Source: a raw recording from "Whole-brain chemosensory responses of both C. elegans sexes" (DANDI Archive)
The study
The authors hold adult C. elegans hermaphrodites and males in a U-shaped microfluidic trap, flow food, pheromone, odour, salt, osmotic and toxic cues past the nose in random order (each 15 s, then 45 s of buffer), and compare neuronal responses between the sexes.

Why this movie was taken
It is one recording of many in that comparison, not chosen for what it shows, and may be uneventful. One adult male (20221014_m5; NeuroPAL strain with GCaMP6s in all neuronal nuclei) receives E. coli OP50 supernatant (food) from 15.0 to 30.1 s, its first presentation in the recording, with buffer before and after. Left panel: whole field, head on the right (nose up), tail on the left, mid-body out of view; green is GCaMP6s (brighter with more calcium), magenta a calcium-insensitive red marker of neuronal nuclei. Right panel: the same head enlarged 2x, GCaMP6s alone in gray. Small specks along the body can be gut autofluorescence. Each frame is a maximum projection of 23 smoothed spinning-disk confocal planes, so depth is lost; 160 frames, about 0.38 s apart, 0 to 59.77 s. Pixels 0.4 µm (left panel). Contrast is fixed; motion and bleaching are uncorrected. No individual neurons are labelled.

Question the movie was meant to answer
Does calcium in head or tail neurons change when the food cue is delivered or removed, and if so where and when?

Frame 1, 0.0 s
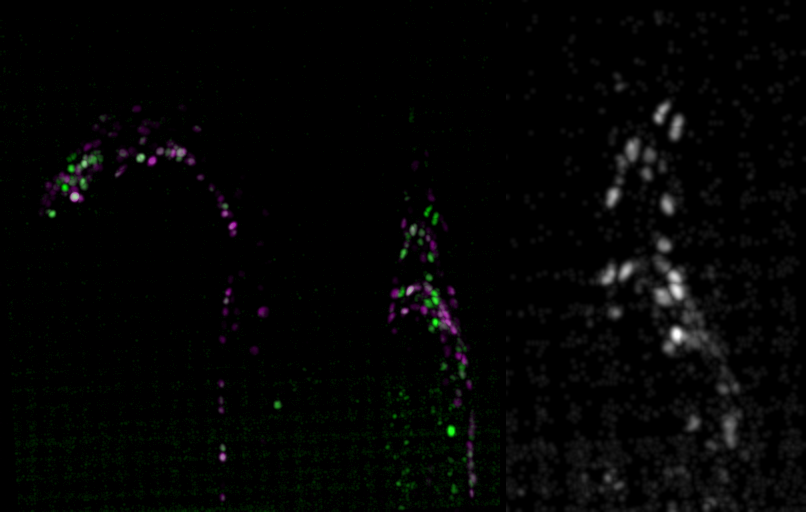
This adult male's nervous system is bathed in buffer, 15 s before food arrives, and nuclear signal differs widely between neurons. The nuclear marker shows neurons packed into the ganglia of the head, strung along the body as what is probably mainly ventral cord, and crowded again in the tail, where males carry many extra neurons for mating, including ray sensory neurons.

In the head, amphid sensory neurons extend dendrites to the nose and sample chemicals there. They pass signals to interneurons in the nerve ring, which shape head and body movement. From other work, food cues raise calcium in some of these cells, such as AWA, and suppress it in AWC, which then rebounds when food is removed. Neuronal calcium enters mainly through voltage-gated channels and spreads to the nucleus, so a nuclear indicator follows activity with some smoothing and delay.

The OP50 supernatant will test whether food onset or removal shifts these levels. For now, a few anterior nuclei and a cluster in the main head ganglia are bright in the GCaMP6s channel, as are several tail nuclei, while many marked neighbours are dim. One frame cannot separate ongoing activity from higher expression, nor show whether the marker is truly independent of calcium; the bright spots behind the head may be gut autofluorescence.

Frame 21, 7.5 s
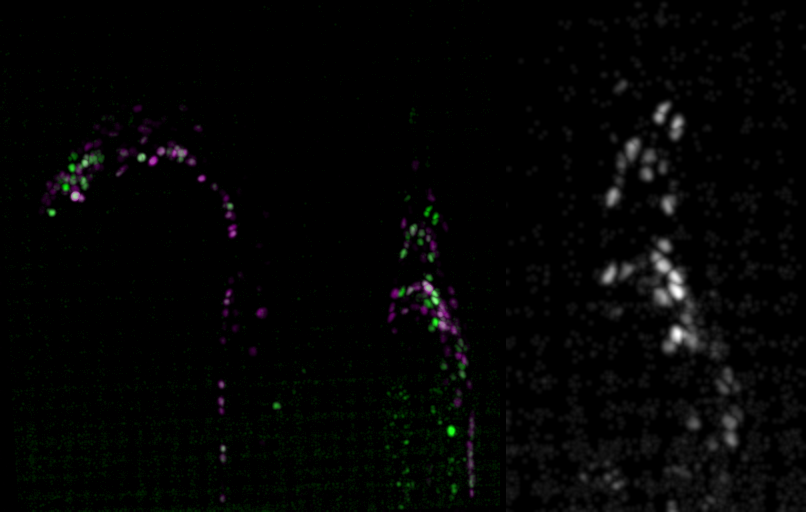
Before any food arrives, the male's brain and ventral cord are already switching state. In the main head ganglia, the nucleus at the front of the bright chain starts to brighten at about 3.8 s and roughly triples its GCaMP6s-channel signal by 7.5 s; the neuron beside the brightest posterior nucleus follows, as do one just behind the chain's bright pair and several ventral cord neurons. An opposing set falls over the same seconds: the inner member of the bright pair across the head, a nucleus behind it, and other head and cord neurons.

The supposedly calcium-insensitive marker changes in these same nuclei, in the same direction, while neighbours hold steady. Movement or bleaching would not drive interleaved nuclei apart, so the marker channel is probably carrying calcium signal as well, or the two channels have been exchanged; I read it as activity from here on.

Some neurons are probably being depolarised, opening voltage-gated calcium channels, while others quieten and clear calcium. In other work, opposing interneuron sets are active in reversals (AIB, AVA, RIM) and forward runs (AIY, RIB, AVB) [PMC8570696]. Cord neurons that switch with the head fit such a motor command, though these cells are unidentified. Most tail ganglion nuclei change little. Any food response must stand out from this background.

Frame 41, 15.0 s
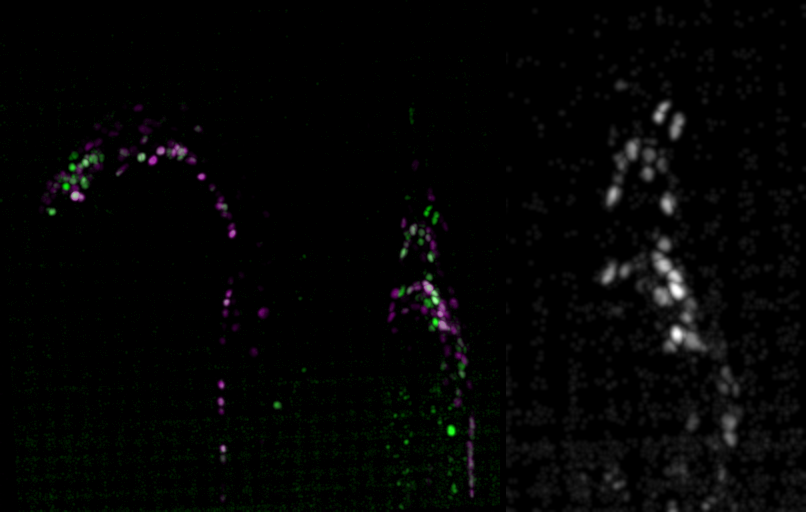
The male's network holds the state it entered by 7.5 s. The nucleus at the front of the bright chain stays on a plateau, the one beside the brightest posterior nucleus finishes its rise, and the ventral cord neurons that joined them keep climbing towards 15 s. A plateau lasting this long suggests sustained depolarisation, with calcium entry balancing its removal, rather than one brief event; slow clearance from the nucleus could contribute.

The opposing set stays low. Across the head, the inner member of the bright pair and the dim nucleus behind it keep fading, more slowly now, and a matching cord neuron is near its minimum, so these cells are probably hyperpolarised or simply silent. At the rear of the anterior cluster, one neuron also rises in the marker channel with the first set. A nucleus on the outer side of the main chain creeps up slightly. Most tail ganglion neurons show no convincing change.

None of this can be a food response, because the OP50 supernatant is only now switched on. Fluid exchange at the nose, sensory transduction and calcium binding by GCaMP6s all take time, so this frame serves as the pre-food baseline, with one neuronal set raised and another suppressed.

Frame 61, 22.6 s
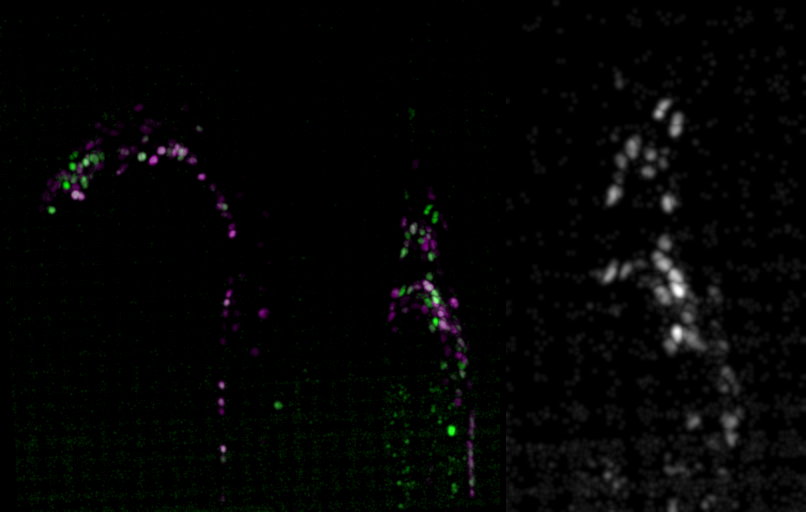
Food switches on a neuron, or a touching pair of neurons, in the inner rear part of the anterior head cluster, in front of the nerve ring. Two adjoining nuclei are almost invisible at 15.0 s, begin to brighten in the marker channel at about 16 s, reach half their rise by 17.3 s and plateau from about 19 s, more than tenfold above baseline. They barely show in the GCaMP6s channel. Their neighbours stay in place and steady, so movement cannot explain it. A two-second lag fits fluid exchange, transduction and nuclear calcium rise in a sensory neuron or a close follower.

Other head neurons change during the same seconds. One just behind the chain's bright pair gives a transient in the marker channel that roughly doubles at 18–20 s and is fading by 22 s; another farther back peaks briefly near 18–19 s. The outer-side neuron, which had crept up before food, climbs much faster and doubles by 22.6 s. These may lie downstream of the sensory input, but spontaneous activity is possible.

The opposing network states barely shift: the front-of-chain and posterior neurons stay high and the inner member of the pair across the head stays low. The tail ganglia show no clear food-timed step.

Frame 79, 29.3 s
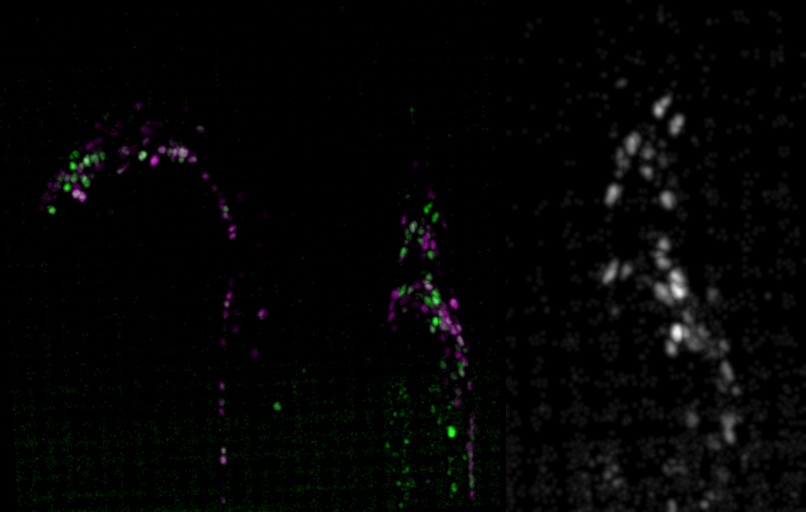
While food continues, the anterior neurons it switched on stay on, and the wider network changes state around them. The two adjoining nuclei sag slightly after their first peak and then recover, so their plateau shows little adaptation over this period. Sustained cation entry through sensory or voltage-gated channels would hold calcium up in this way.

From about 25 s, the front-of-chain neuron dims sharply, followed by the one beside the brightest posterior nucleus and their ventral cord partners. Within a second or two, members of the opposing set brighten, including one head neuron near the posterior group and a cord neuron. Calcium is therefore moving in opposite directions across head and body, as before food, which argues against bleaching. The inner member of the pair across the head does not join this rise.

The change comes about 10 s after food onset. In other recordings, bacterial stimuli drive maximal responses in command and motor neurons after tens of seconds, later than in sensory cells [PMC13661047], so food may have promoted it; the earlier switch in buffer shows that it can also occur without food. The outer-side neuron stays high and rises only slightly. The tail ganglia show no clear food-locked response.

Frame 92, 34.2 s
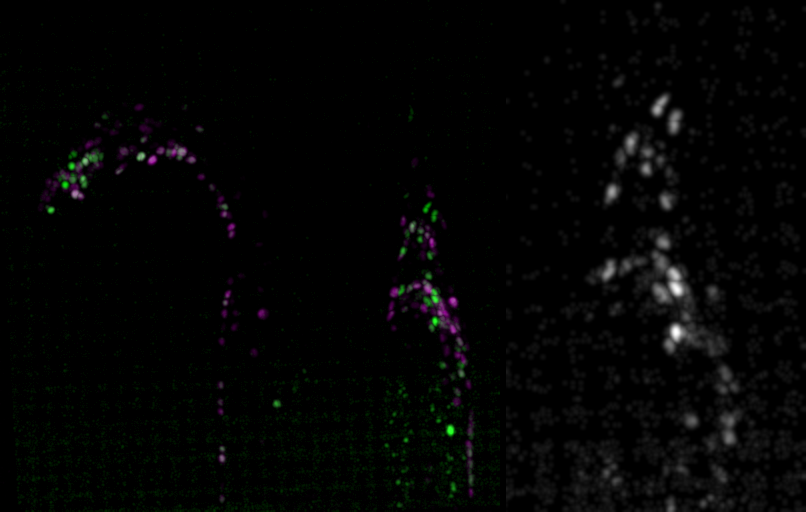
Removing food switches the responding anterior neurons off. The two adjoining nuclei begin to fall at about 30.5 s, half a second after the valve closes, are halfway down by about 32.3 s, and are close to baseline by 34.2 s. The delay to half-change, about 2 s, matches that at onset, so these cells track the food cue itself; the tail of the decline probably includes fluid washout and slow calcium clearance.

A large neuron beside them peaks at about 33.5 s, but it had been climbing since about 26 s, before removal, so it is not a clean off response. A strong, synchronised AWC-like rebound is not evident, although a weak one could be hidden by overlap.

The network stays in its switched state at first: the front-of-chain and posterior neurons and their cord partners are near their lowest, while the opposing head and cord neurons peak at about 30–31 s and begin to fall. The outer-side neuron is at its highest around removal and only starts to ease by 34.2 s, so it follows food poorly compared with the anterior cells. The tail ganglia show no clear off response.

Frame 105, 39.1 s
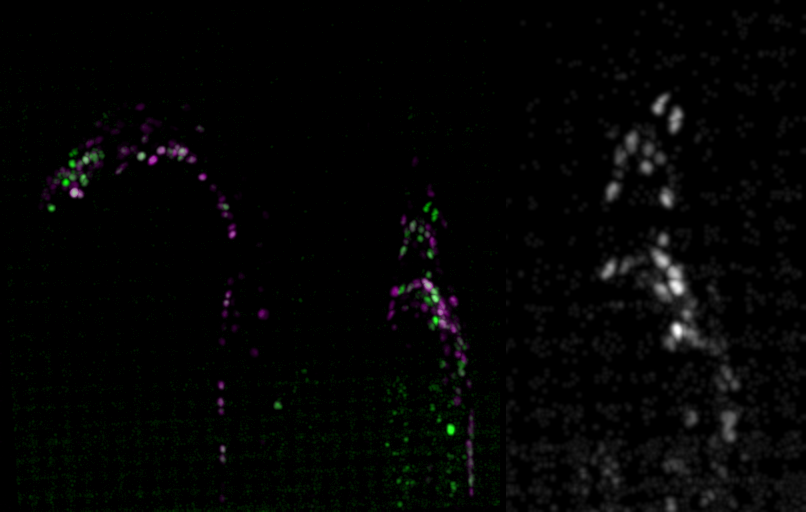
The network flips back to its earlier state about five seconds after food leaves. The front-of-chain neuron raises its GCaMP6s signal again from about 35 s and is on a plateau by 37–39 s; the neuron beside the brightest posterior nucleus climbs with it, and ventral cord partners start up a second or two later. The opposing head and cord neurons fall over the same seconds. Opposite changes in nuclei scattered from head to body fit command-state switching, and a roll of the head would not produce them. The lag leaves room for a late influence of food withdrawal, but a similar switch occurred in buffer before food.

The anterior neurons that were on during food complete their decline and are silent by about 39 s, so their response has ended while the network goes on changing. The outer-side neuron fades slowly from about 35 s in both channels, with no abrupt step. Its slow rise and slow fall around the food period could reflect a weak, prolonged response or a separate spontaneous episode.

Tail ganglion neurons show no convincing food-off response.

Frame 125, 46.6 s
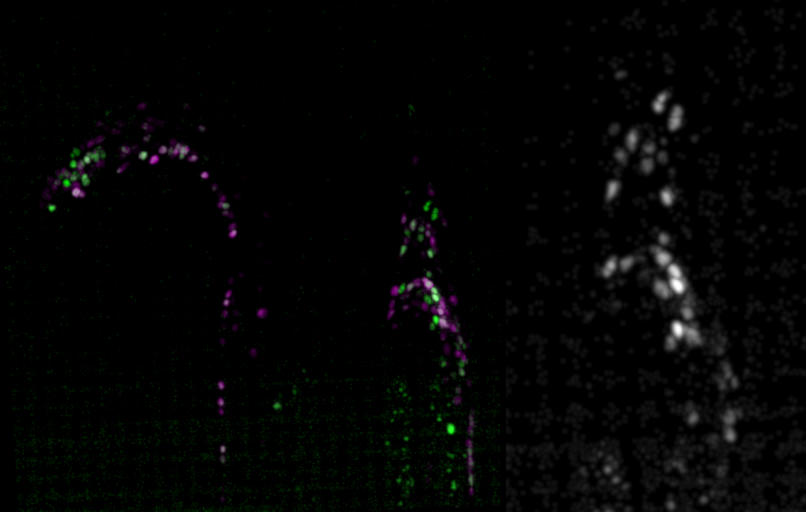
Well into buffer, the male's network holds the state it returned to. The front-of-chain neuron keeps its plateau, the one beside the brightest posterior nucleus has reached its own by about 41–42 s, and their ventral cord partners continue upward, although most stop short of their pre-food peaks. Renewed, sustained depolarisation explains this better than a single burst. The opposing cord neuron and its partner near the posterior head group sink to their minimum.

Across the head, the inner member of the bright pair brightens gradually throughout, although the front-of-chain neuron is still high. It fell as that cell rose early in the recording and stayed low when that cell quietened during food, so it is not a simple mirror image; it probably receives another, slower input.

The anterior neurons that responded to food remain silent, with no delayed rebound. The outer-side neuron keeps fading towards its early level. The tail shifts slightly without a convincing stimulus-related response.

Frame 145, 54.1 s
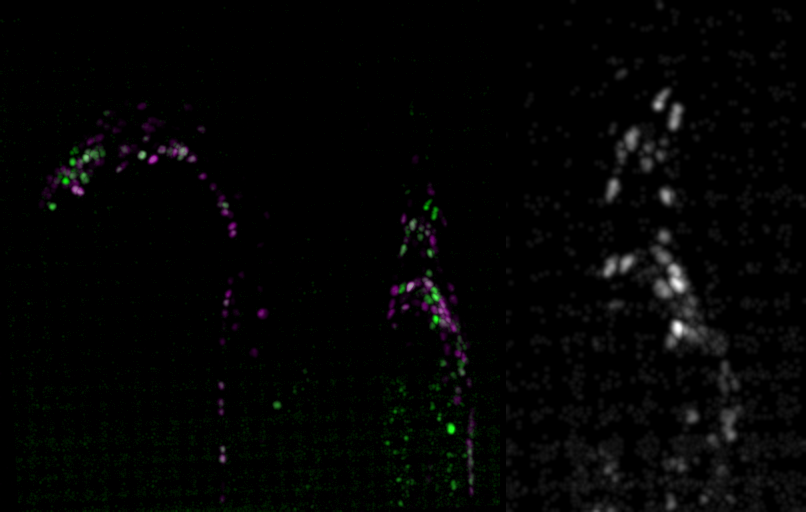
The male's network switches again about 20 s after food removal, with no cue to prompt it. From about 50 s, the front-of-chain neuron falls, followed by the neuron beside the brightest posterior nucleus and their ventral cord partners. The opposing cord neuron and its partner near the posterior head group rise from about 51 s. Oppositely directed changes along the body argue against bleaching or head roll and point to a spontaneous command-state transition like those seen before and after food.

Across the head, the inner member of the bright pair rises steeply between 48 and 51 s and roughly matches its partner. A dim nucleus behind it joins from about 48 s, peaks near 52–53 s and weakens by 54.1 s. Both also faded together before food, so they may share input, although the second cell returns sooner.

Such a switch in constant buffer weakens the case that the similar one late in food was caused by food. The anterior food-responsive neurons stay silent throughout, so their activity is independent of this switching. The tail ganglia show no response that can be tied to a cue.

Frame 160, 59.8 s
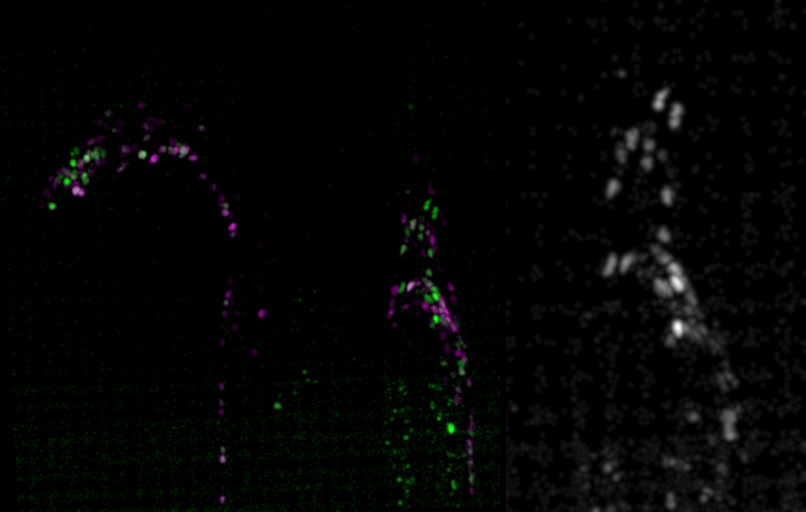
The male ends the recording in a network state much like the one it began with. The front-of-chain neuron, the one beside the brightest posterior nucleus and their ventral cord partners sink to low levels, while the opposing cord and posterior head neurons peak at about 57–58 s. Across the head, the inner member of the bright pair stays high and dims only slightly, whereas the nucleus behind it falls to about half its peak, so the two share some input but are not one unit. These slow plateaus, lasting many seconds, fit mutually opposed neuronal groups held by recurrent synapses and gap junctions; that mechanism is a guess here.

The anterior neurons that food switched on remain at baseline, almost 30 s after buffer returned. Tail ganglion nuclei move slightly without a clear new change.

Over the minute, two kinds of activity coexist. Anterior head neurons turned on and off with food, each time within about 2 s, while many other neurons switched slowly before, during and after it. One presentation cannot show how reliable the food response is, or whether food moved the timing of the slow switches; repeated presentations and identified neurons would.

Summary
This male's food cue switches on neurons in front of the nerve ring while a brain-to-body network switches slowly by itself. The marker described as calcium-insensitive carries much of the evidence: many nuclei change several-fold in it beside steady neighbours, in the same direction as GCaMP6s where both are visible. It probably contains calcium signal, perhaps because the channels were exchanged; this should be checked in the raw data.

Two adjoining anterior nuclei are near background before food, half-risen at 17.3 s, on a plateau until food ends, half-fallen at 32.3 s and silent by about 39 s. Separately, the front-of-chain neuron, the neuron beside the brightest posterior nucleus and several ventral cord neurons are high from about 5–7 to 26–27 s and 37–39 to 51–53 s. An opposing head and cord set is high at 0, 30 and 57 s. These plateaus probably reflect sustained depolarisation and its end.

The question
Yes, in the head. The anterior nuclei rise more than tenfold and follow food (15.0 to 30.1 s) about 2 s late at both onset and removal. The matching cell in another male behaves similarly to food, and no equivalent appears in a buffer-switch control hermaphrodite. A neuron behind the chain's bright pair gives a transient near 18–24 s, and an outer-side neuron climbs during food but had begun to creep up earlier and fades only after about 35 s; both are weaker candidates. No clear off response appears, and the tail ganglia show none that is food-locked. Weak responses, including those of AWA or AWC, cannot be excluded.

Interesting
1. The food cells barely adapt over 15 s. BAG neurons, which are tonically active while carbon dioxide stays high [PMC3115024], are one guess, if the supernatant carries it; other anterior sensory or pharyngeal neurons are as possible. Confidence is high for the response, low for identity. Use NeuroPAL colours, and compare supernatant with gas-matched medium.

2. Head and ventral cord neurons switch together in two opposing groups, resembling forward and reversal command states. Confidence is moderate to high for the groups, low for which is which. Identify cells and correlate traces over the whole recording.

3. The network switches about 10 s into food and again about 5 s after removal, but similar switches occur in buffer at about 4 and 51 s. Food may bias their timing. Confidence is low. Align switches to many food and buffer pulses, given at different starting states.

